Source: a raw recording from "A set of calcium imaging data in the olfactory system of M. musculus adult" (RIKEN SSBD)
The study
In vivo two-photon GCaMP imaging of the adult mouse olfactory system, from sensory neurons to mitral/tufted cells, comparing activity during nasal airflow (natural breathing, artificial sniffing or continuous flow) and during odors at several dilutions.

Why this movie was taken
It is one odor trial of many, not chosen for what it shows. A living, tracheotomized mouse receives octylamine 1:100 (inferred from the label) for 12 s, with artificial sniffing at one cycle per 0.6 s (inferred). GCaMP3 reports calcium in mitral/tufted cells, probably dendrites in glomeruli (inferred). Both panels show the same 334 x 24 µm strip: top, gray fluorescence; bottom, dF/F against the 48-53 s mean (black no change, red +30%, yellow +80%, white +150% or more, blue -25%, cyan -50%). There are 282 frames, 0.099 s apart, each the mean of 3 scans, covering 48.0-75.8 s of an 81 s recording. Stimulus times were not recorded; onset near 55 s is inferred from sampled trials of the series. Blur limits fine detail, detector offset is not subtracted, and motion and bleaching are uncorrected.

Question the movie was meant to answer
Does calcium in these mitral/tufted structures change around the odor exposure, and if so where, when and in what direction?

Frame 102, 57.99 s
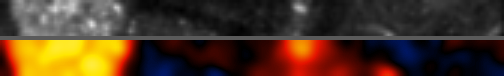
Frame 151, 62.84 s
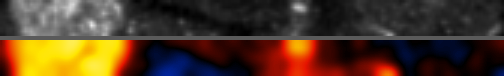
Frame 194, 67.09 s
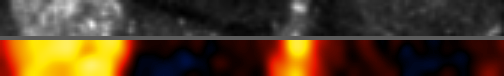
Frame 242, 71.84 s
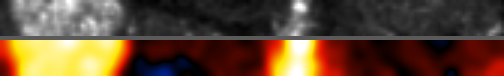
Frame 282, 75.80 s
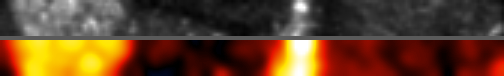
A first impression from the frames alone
Tufts switch from sniff-paced bursts to a nearly unmodulated plateau at the probable odor offset, while mean calcium rises. Seen: the regular stripes in the kymograph fade after about 67.6 s. Earlier measurements give a swing falling from about 20% to 3-5% either way, while the mean climbs from about +95% to +120%. The dimmer territory still follows the sniff, so airflow has probably not stopped. Established: GCaMP3 decay after input loss should lower the signal, not raise it. Inference: candidates are octylamine retained in mucus giving tonic input, relief of sensory-axon depolarization block as the odor thins, loss of phasic presynaptic inhibition, or self-sustained tuft depolarization. A higher mean with less rhythm after odor removal is not explained by the background.

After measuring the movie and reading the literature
Smell ends, rhythm fades, calcium stays high
When octylamine probably stopped, two strongly responding patches in one strip of a mouse's olfactory bulb lost most of their sniff-by-sniff calcium pulsing while calcium stayed high or rose for several seconds, in 4 of 4 trials, and a neighbouring area kept its weak sniff rhythm.

What cannot be tested comes first: valve, airflow, odor concentration and sensory-axon activity are missing, so the cause is open. Only one field, odor and dilution was available.

Mitral and tufted dendrites pulse with each sniff while odor is present. Here two strongly driven territories lose most of that pulsing about 12 s after onset, when odor should end, in 4 of 4 trials. In the left territory the rhythm falls from 27-33 points of dF/F to 3-8, and in the middle tuft from 28-33 to 3-6; no 3-s window during odor was below 25. Mean calcium meanwhile rises in both.

The first reader's wording needs narrowing. The left territory had little rhythm before odor, and the residue at 69.5-72.5 s is about that size or larger, so the odor-amplified part is what goes. Its rise is brief: troughs fill, a maximum comes near 70 s, and by the end it is near or below late odor in three trials. The middle tuft stays high, but after 72.5 s regains a 6-13 point rhythm in reverse phase, in 4 of 4.

The right area is the positive control. Its rhythm persists in 4 of 4, so sniffing had not stopped, and it steps up by 21-28 points near 67 s.

Could processing have made this? Averaging three scans costs about 5% of a 0.6 s rhythm (calculated), equally before and after. Blur, colour ceiling, patch averaging and in-plane motion do not explain it. The left territory pulses strongly at equal or higher brightness at onset, so saturation is not the cause there; in the middle tuft it may contribute. The excerpt ends at 75.8 s, so recovery is unseen.

My preferred inference is octylamine lingering in mucus, giving steady drive, with the rise coming from relief of adaptation, block or inhibition. The reversed late rhythm fits clean-air sniffs lowering the dose, but the left territory shows no consistent reversal. Release of bulb inhibition and a flow change remain open.

The record is silent and the source paper was not found; it may plot these traces. The nearest paper opened, PMC8059884, shows loss of inhalation coupling at higher concentration, tonic responses and slow return after offset in glutamate signals, and suggests sorption. What remains new is a repeatable switch at probable offset with sustained or raised calcium beside a still-rhythmic area. It is robust within this field, unexplained, and of moderate interest. Sensory-axon imaging, a dilution series and stimulus logs would decide.

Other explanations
1. Release from feedforward, presynaptic or lateral inhibition at offset (about 25%). For: R steps up at once in 4 of 4; M far exceeds its odor level. A shift to rhythmic inhibition could also reverse M's phase. Against: needs lasting drive for over 8 s; no input data.
2. Change of odor or flow schedule near 67 s (about 12%). For: no logs; the R step and a modest R phase drift; vacuum and pressure effects after odor are known in lateral bulb. Against: R rhythm keeps its frequency and similar size.
3. Self-sustained tuft depolarization without input (about 8%). Nothing here isolates it; the late return of rhythm in M (4 of 4) counts against a state detached from the sniff.
4. Indicator saturation or imaging artefact. A: about 2%; A pulses strongly at onset at equal or higher brightness (mean 205-248, SD 24-28). M: partial saturation not excluded. At matched level (180-230) its fluctuation falls only from 15.8-27.7 to 8.7-19.8, on 3-13 frames, and its final 260-310% exceeds its onset peak.

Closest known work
Nearest: PMC8059884 (opened, passages read). Same: higher odor concentration reduces inhalation coupling of glutamate on M/T dendrites, some responses are tonic, some return slowly after offset, sorption or clearance proposed. Left as new: a repeatable switch at probable offset, in M/T calcium under artificial sniffing, with equal or higher mean and a still-rhythmic neighbour.
PMC6768483 (opened): sensory-axon glomeruli of lateral bulb respond after odor removal, linked to vacuum and pressure. Differs: not loss of rhythm in an already driven glomerulus.
PMC3578271 (opened): juxtaglomerular OFF cells. Differs: cell type, transient.
PMC7073388 (opened): GCaMP3, amines, M/T; respiration-locked power grows during odor. Differs: 2 s odor; no offset switch in the passages read.
PMC6597857 (opened): M/T excitation can outlast 4 s after one artificial inhalation. Differs: single inhalations.
PMC3610170 (opened): sniff bursts at offset can mimic offset responses in awake mice. Differs: sniffing here is artificial by the metadata.
PMC4672005 (opened): passages held nothing on offset calcium. PMC5719977 and PMC11908152: no match for offset terms.

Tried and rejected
Colour-scale ceiling: unclipped gray shows the same; gray clipping in A was at most 0.5% of pixels in sampled frames after 67 s and in late odor. In-plane motion: at most 0.15 px of 0.66 µm; axial focus not testable. Phase cancellation: 2-µm patches and the A core show the same loss. Saturation in A: matched-brightness residual SD 20-25 before, 3-7 after. Opposite-phase light from R cancelling A: R's absolute amplitude is 5-9 against about 57 in A during odor. Sniffing stopped: R remains rhythmic.
Not rejected: saturation in M, focus change, unlogged flow change. Withdrawn from my first draft: an 'about 8-fold' loss for both territories (now 3.5 to 11) and a smooth M until the end.

